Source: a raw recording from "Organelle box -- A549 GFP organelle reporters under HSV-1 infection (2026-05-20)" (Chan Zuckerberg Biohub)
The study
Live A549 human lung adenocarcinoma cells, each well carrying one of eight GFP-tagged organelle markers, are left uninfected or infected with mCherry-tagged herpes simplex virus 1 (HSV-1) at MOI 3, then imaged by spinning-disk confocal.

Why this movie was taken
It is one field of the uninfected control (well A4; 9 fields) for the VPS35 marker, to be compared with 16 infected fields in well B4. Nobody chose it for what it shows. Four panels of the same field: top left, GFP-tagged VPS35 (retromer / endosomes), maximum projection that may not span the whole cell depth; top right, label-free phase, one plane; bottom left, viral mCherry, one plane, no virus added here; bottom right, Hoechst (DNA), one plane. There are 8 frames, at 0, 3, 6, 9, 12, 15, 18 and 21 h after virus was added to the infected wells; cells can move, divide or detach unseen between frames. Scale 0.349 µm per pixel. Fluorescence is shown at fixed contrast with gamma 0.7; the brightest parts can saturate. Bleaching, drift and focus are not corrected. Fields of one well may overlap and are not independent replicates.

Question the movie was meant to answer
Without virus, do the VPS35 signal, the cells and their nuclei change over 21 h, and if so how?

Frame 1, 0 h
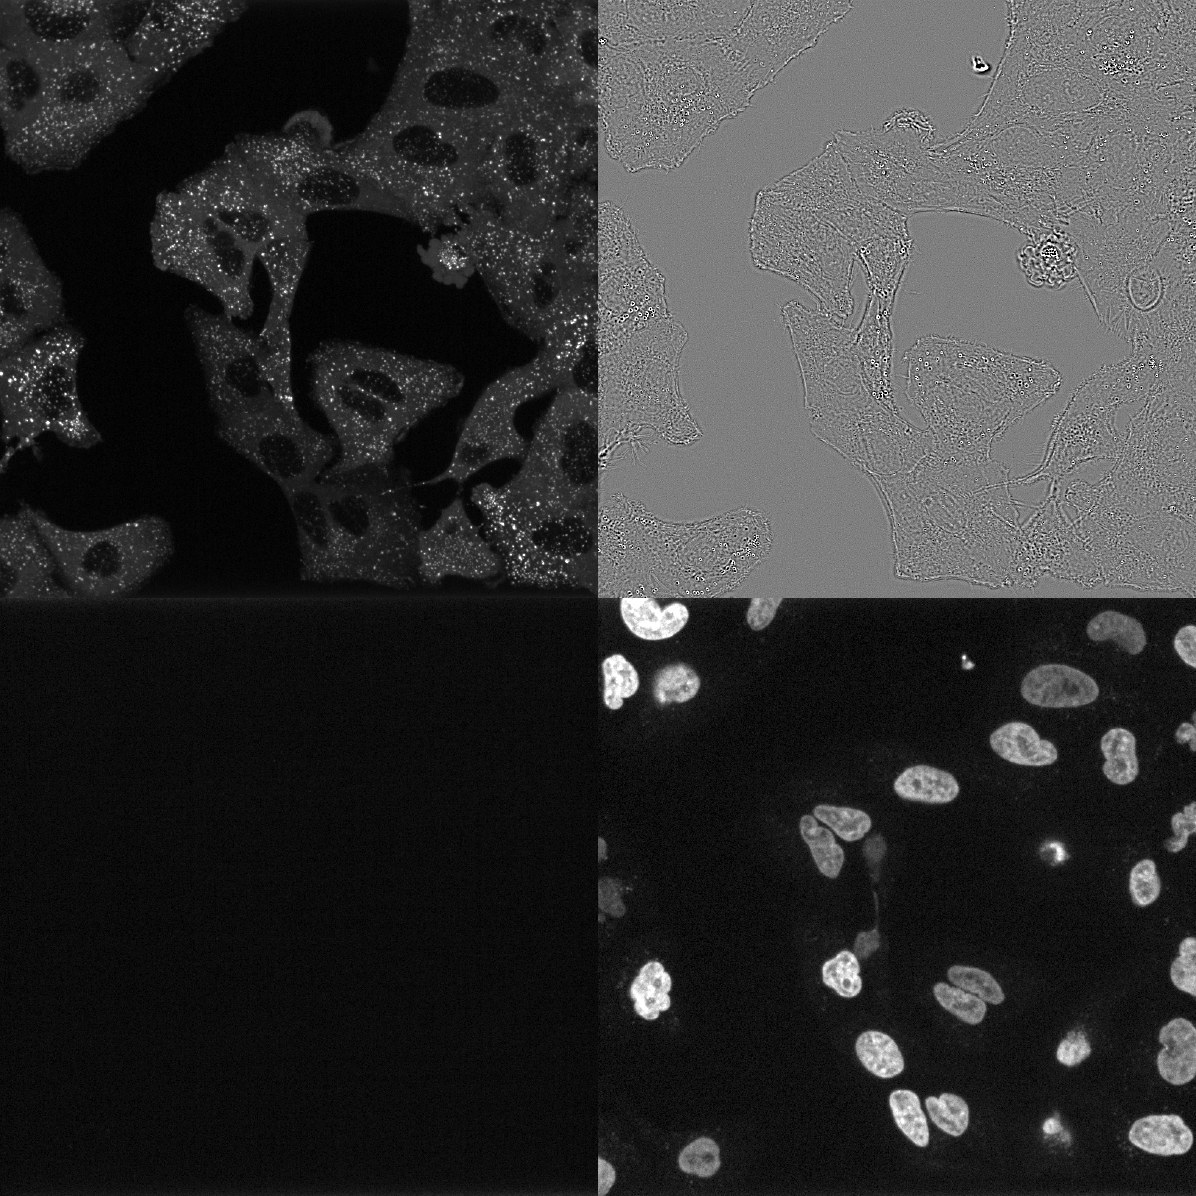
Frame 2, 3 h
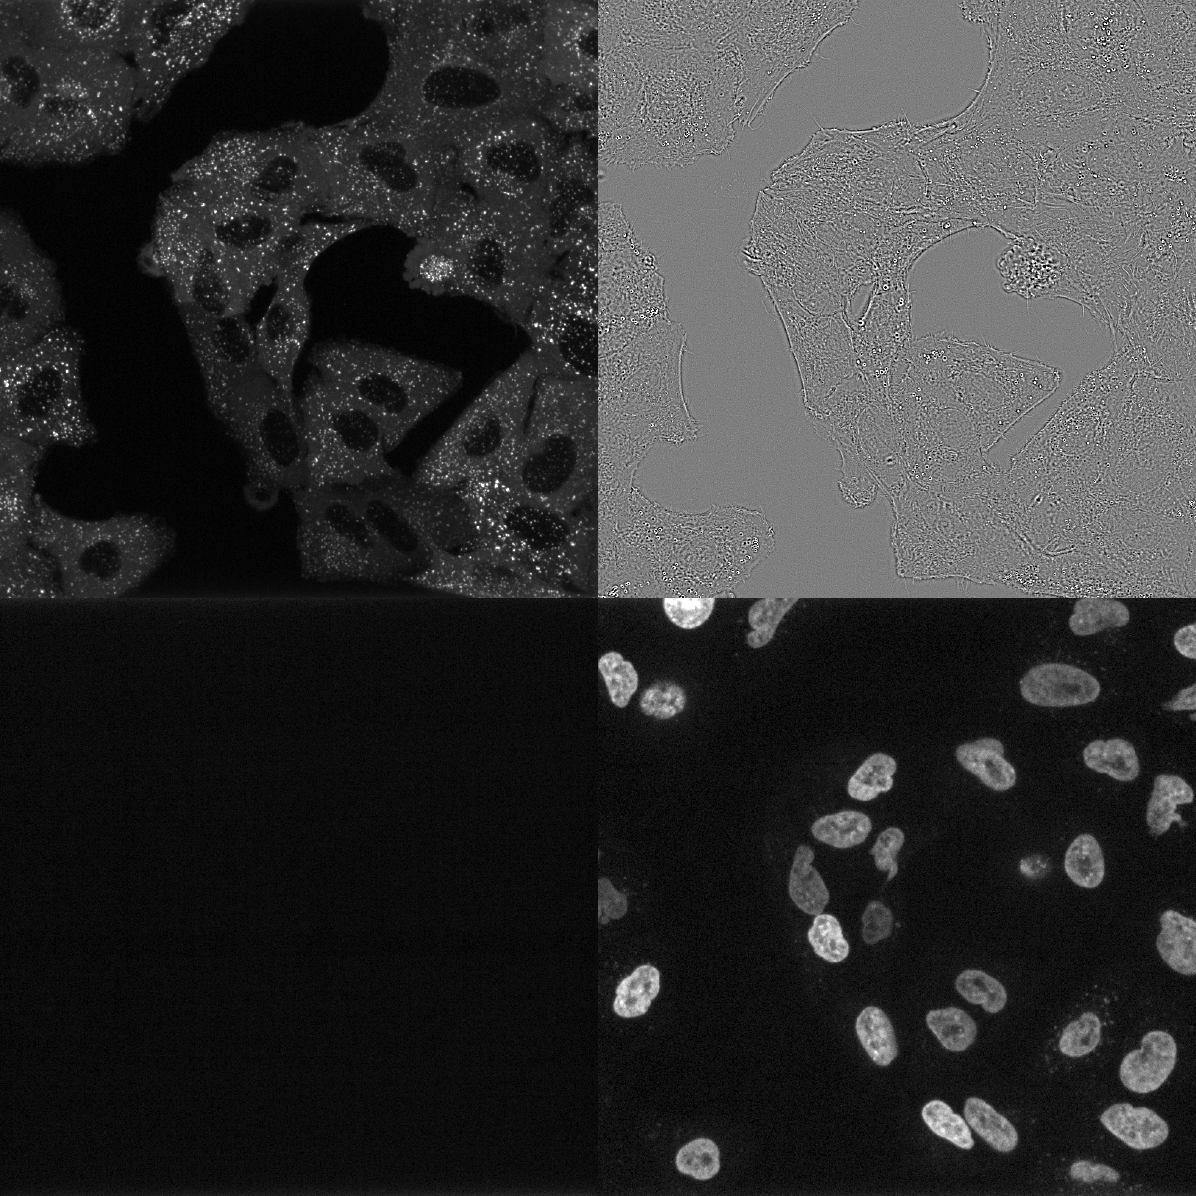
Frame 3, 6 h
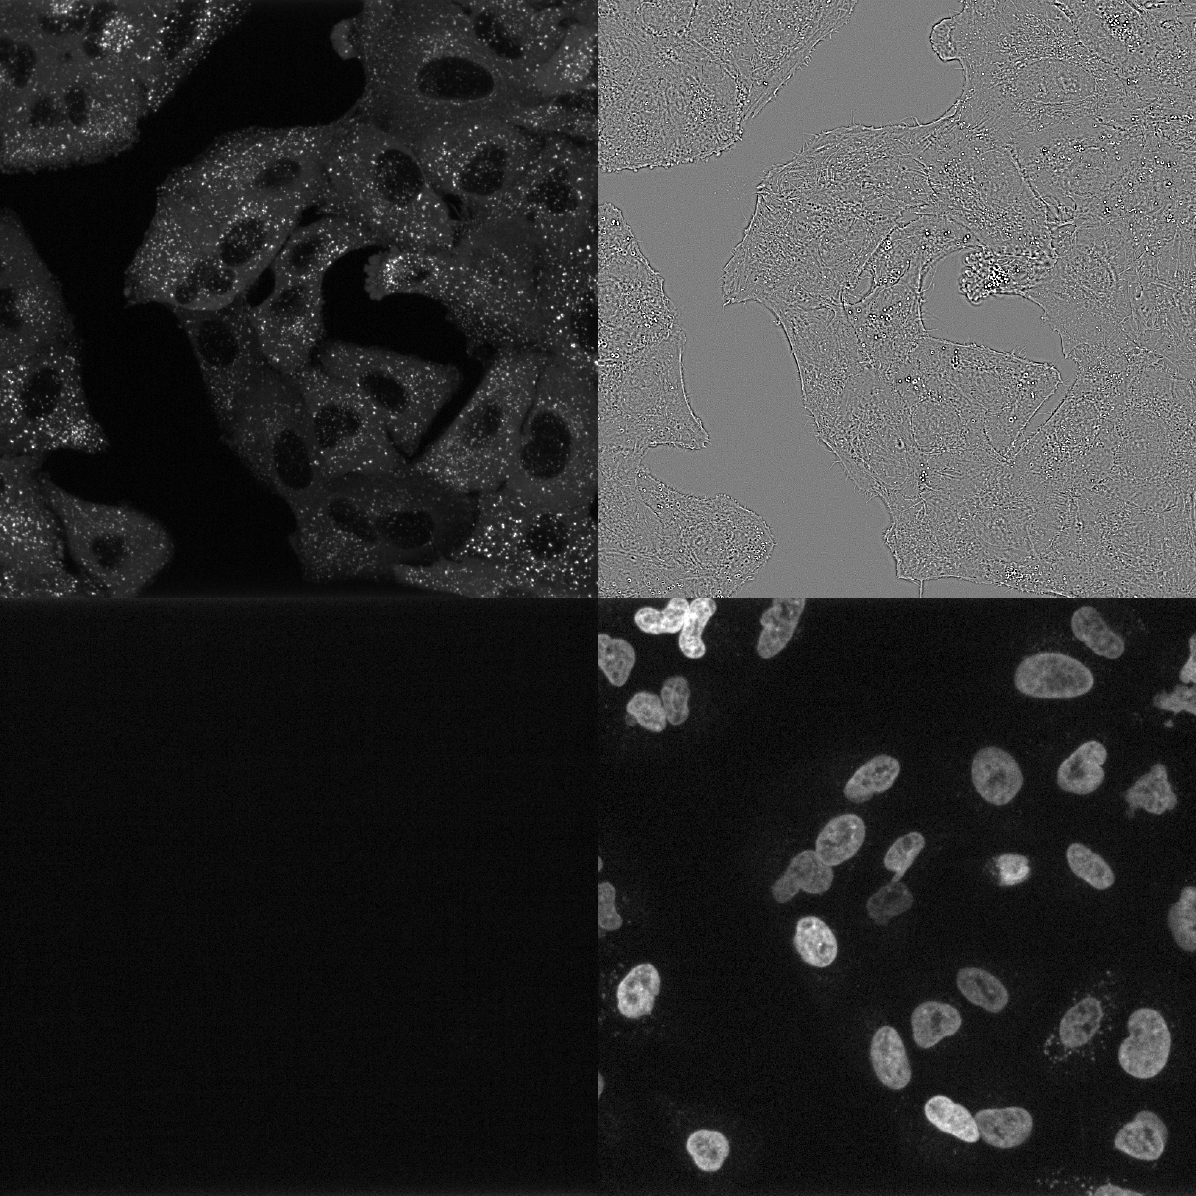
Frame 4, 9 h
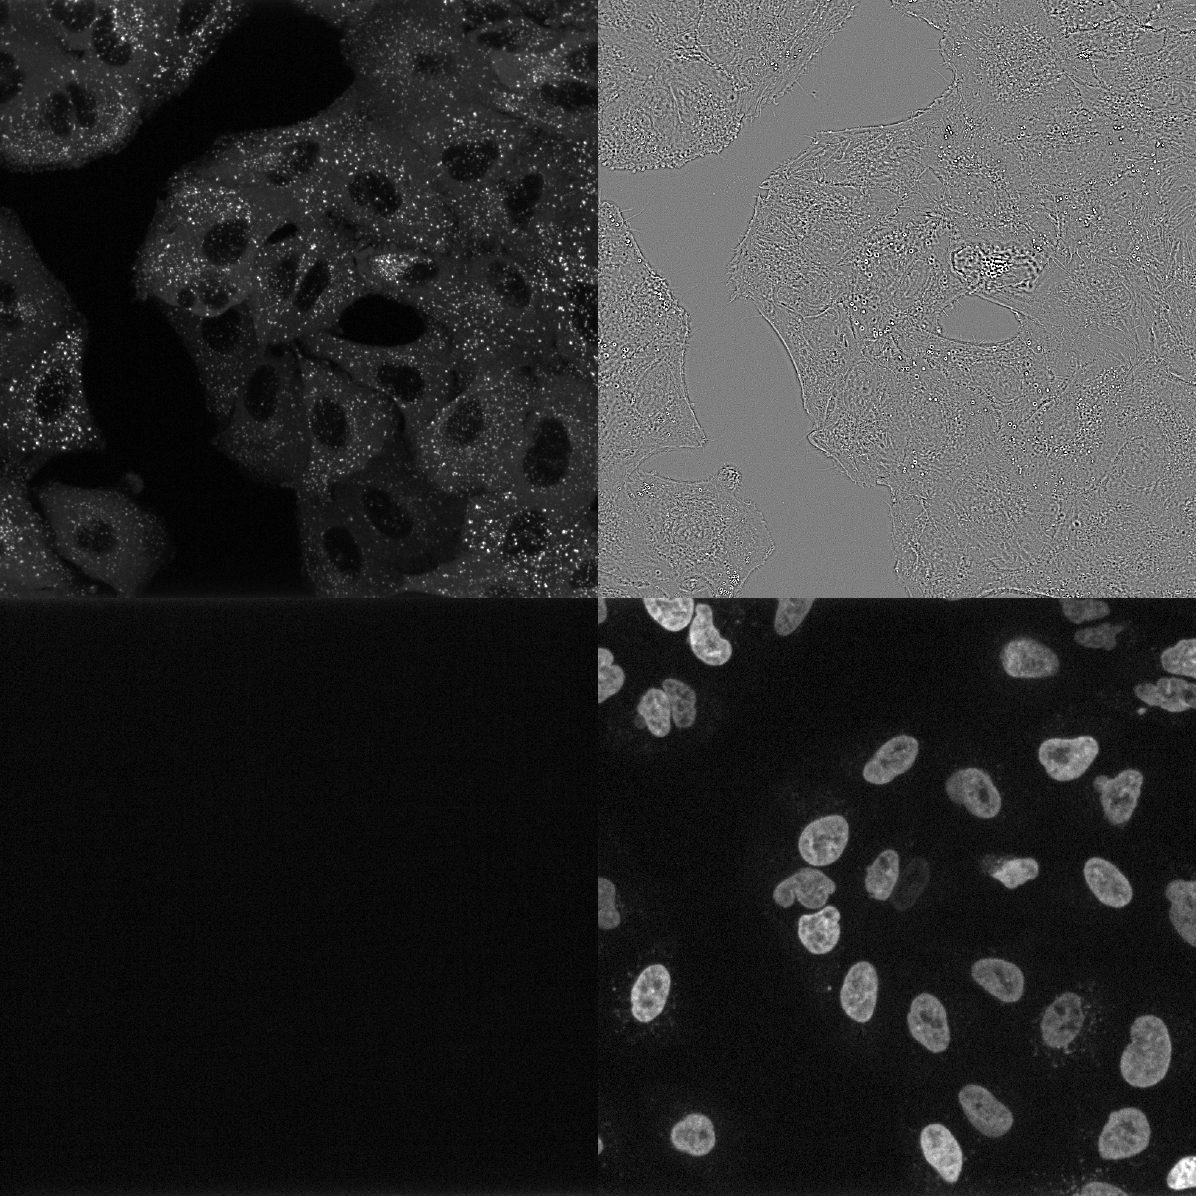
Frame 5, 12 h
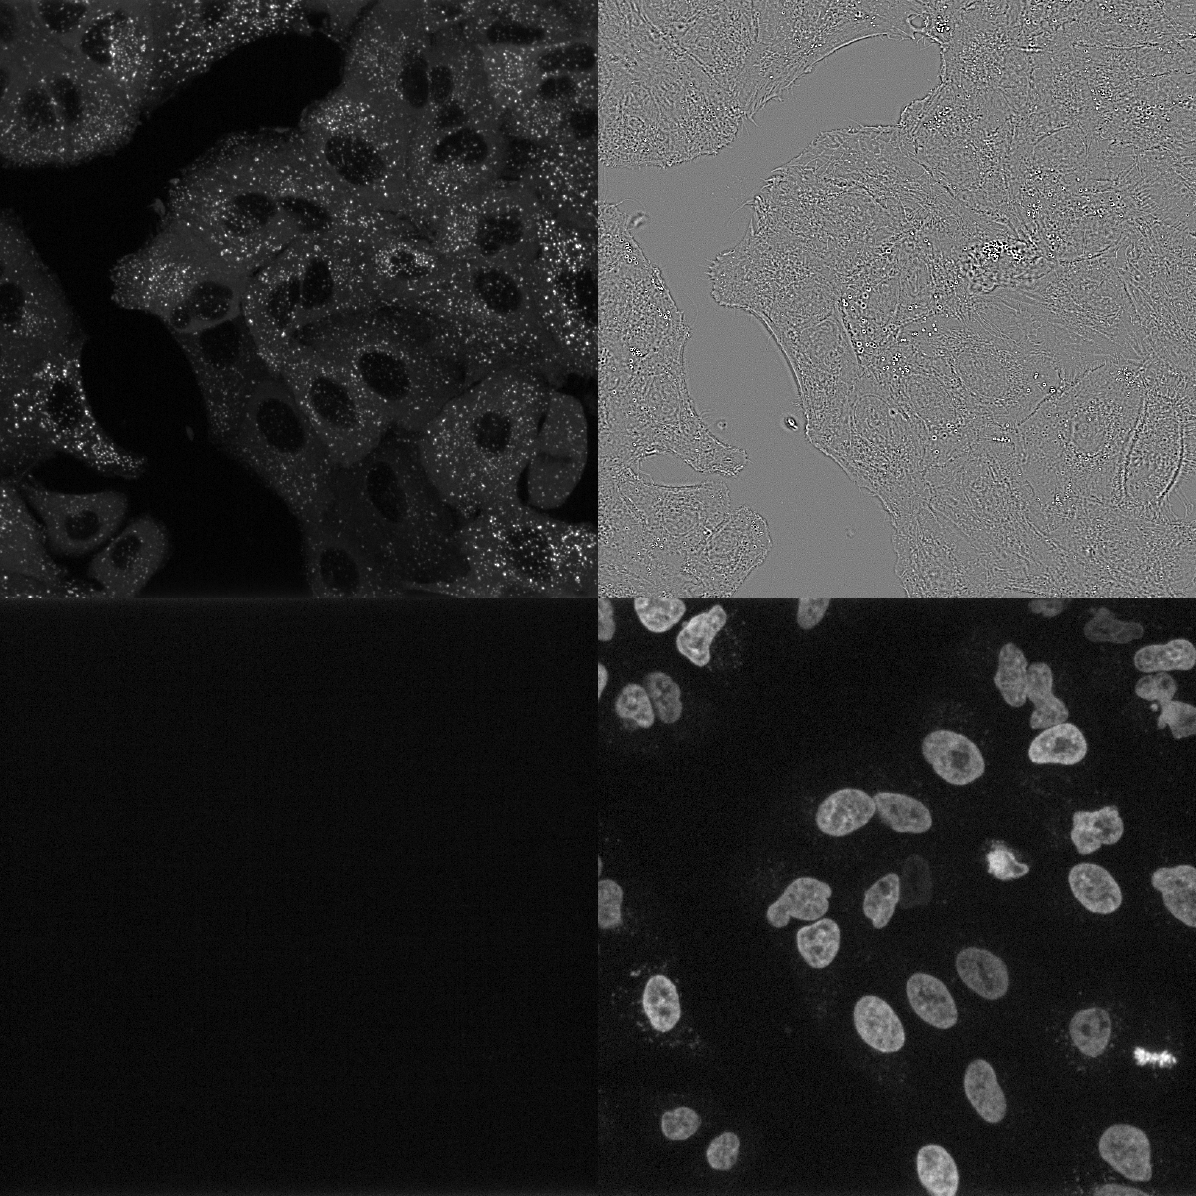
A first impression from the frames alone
Chromatin-bridged nuclei draw together instead of parting and may stay paired for 21 h. Seen: a thin Hoechst strand joins two faint DNA bodies at 0 h. At 3 h one nucleus carries a tail pointing at the other, at 6 h they nearly touch, and at 9-12 h they lie side by side with one much dimmer. At 15 h the dim body still lies beside a brighter nucleus, and at 18-21 h a faint overlapping or double body occupies about this place. Known: sisters joined by a chromatin bridge can fail abscission, regress to a binucleate cell, or break the bridge. Inference: the bridge shortened and the nuclei came together, which suits regression to one binucleate cell better than rupture by cells crawling apart. If the late faint pair is the same two nuclei, both have left the imaged plane together, perhaps under crowding or before extrusion. A division of the dim nucleus at 18-21 h is the main alternative, and identity after 12 h is uncertain. The notes stop following this pair at 9 h.

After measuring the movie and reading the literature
Thread-joined nuclei draw together over nine hours
In one spot of one uninfected culture, two nuclei joined by a thin DNA thread moved from about 33 to 10 micrometres apart over nine hours instead of parting, but the images cannot show whether they share one cell.

The limit comes first. Whether these nuclei share one cell cannot be decided here. I had read the even VPS35 haze between them as common cytoplasm, so I measured how often that haze dips between other touching nuclei. In 46% of 1003 such measurements it dips no more than in the target at 0 h, and in 22% no more than at 3 h. A hidden border is therefore quite possible, the more so because VPS35 is shown as a maximum projection.

What is seen, in one pair: at 0 h two faint DNA bodies lie about 33 µm apart with a thin Hoechst strand between them, well above background over most of its length but not proven unbroken. At 3 h one nucleus carries a tail aimed at the other, at 6 h the tail reaches it, and at 9 h they lie side by side, 10 µm apart; the distance is 13-14 µm at 12-15 h. General crowding does not explain this easily: of 36 control pairs at similar starting distance, the median moved apart, one closed by 20 µm or more, and none closed steadily to 12 µm. One nucleus dims strongly while its VPS35 hole stays deep, so it probably left the single Hoechst plane (inference).

After 15 h identity is only likely. Two overlapping outlines at 18 h and two dim bodies at 21 h suit the same pair, and assignment prefers it by a small margin. But the 18 h body is no larger than one nucleus, and the 21 h bodies are small enough to be daughters.

The first reader's view that the nuclei drew together rather than being torn apart is supported to 15 h. Regression into one binucleate cell is plausible, and the neck, nowhere under 8.4 µm, is wider than a midbody canal (established knowledge). Yet mitosis was not filmed and no furrow is seen to regress. I give about 45% to a binucleate cell formed before filming, 20% to regression at 0-3 h and 25% to sisters that stayed separate. Whether the thread pulls is untested.

None of five other movies shows a second case; the two infected ones can be scored only early. In A4_3 a sister pair with partly threaded tips moved apart to 35-44 µm.

The record has no paper. The nearest opened paper filmed bridged mammary epithelial cells becoming binucleate or keeping nuclear strings for up to 21.3 h. What is left is a distance course for one linked pair in unperturbed A549 cells, not found in the searches made. A membrane marker, full Hoechst stacks and 5-10 min sampling would decide it.

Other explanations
1. Two sister cells still bridged or touching, which approach without merging, about 25%. For: VPS35 misses many borders. Against: no narrow canal at 0 h.
2. Furrow regression just before or within 0-3 h, about 20%. For: the neck is the narrowest part and widens. Against: already 8.4 µm wide.
3. One lobed nucleus stretched into two, then relaxing, about 8%. For: lobed nuclei are common. Against: two bodies at different focus from 9 h.
4. Other, including two unrelated cells, about 2%.
Separately, the 18-21 h pair may be other nuclei or daughters of one, about 35%. For: areas in a check, thin assignment margin in a check. Against: no condensed chromosomes seen there, two outlines already at 18 h.
Artefact: Hoechst is one plane, so dimming and gaps in the strand can be focus. Distances are lateral only, but a 23 µm fall is more than tilt of a flat cell would plausibly give (inference). VPS35 is a maximum projection and can hide a border; this directly limits the one-cell reading. Three-hour sampling hides breaks and fusions. Saturation does not affect the strand.

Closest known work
Nearest, PMC3343085 (opened, passages read): filmed chromatin bridges in human mammary epithelial cells ended as binucleate cells (n=3) 4.6-12 h after anaphase, or as incompletely abscised cells with nuclei joined by a string (n=4); strings still seen at 21.3 h. Same: thread-linked nuclei over many hours and a possible binucleate outcome. Differs: anaphase filmed, boundary resolved, other cell type and cause. Left as new: only the distance course of one linked pair in unperturbed A549 cells.
PMC12528419 (opened, passages): bridged nuclei are under LINC- and actin-dependent tension, which furrow regression would likely lessen. Not re-approach.
PMC12217976 and PMC8699595 (opened, passages): unresolved bridges lead to furrow regression and binucleation or to breakage.
PMC10509460 (opened, passages): SiR-Hoechst plus light can cause anaphase bridges; another dye, and this bridge exists at the first frame.
PMC5192180 (abstract only): checkpoint failure gives a binucleate outcome.

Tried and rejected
Border test by VPS35 haze: run against 1003 touching pair measurements and found blind; my earlier use of it as evidence for one cytoplasm, and of A4_3 as proof that it can find borders, is withdrawn. At 12 h the A4_3 sisters' profile also has only a broad, shallow low (12.6-15.6 between 22s). Half-maximum areas to test late identity were unstable. The automatic thread search gave 259 mostly false candidates and a truncated printout, so no rate is given. DNA content was not measured, as Hoechst is one plane. The straight-line VPS35 profile at 0 h crossed a cell-free gap and was redone along the thread. Phase showed no decisive border.

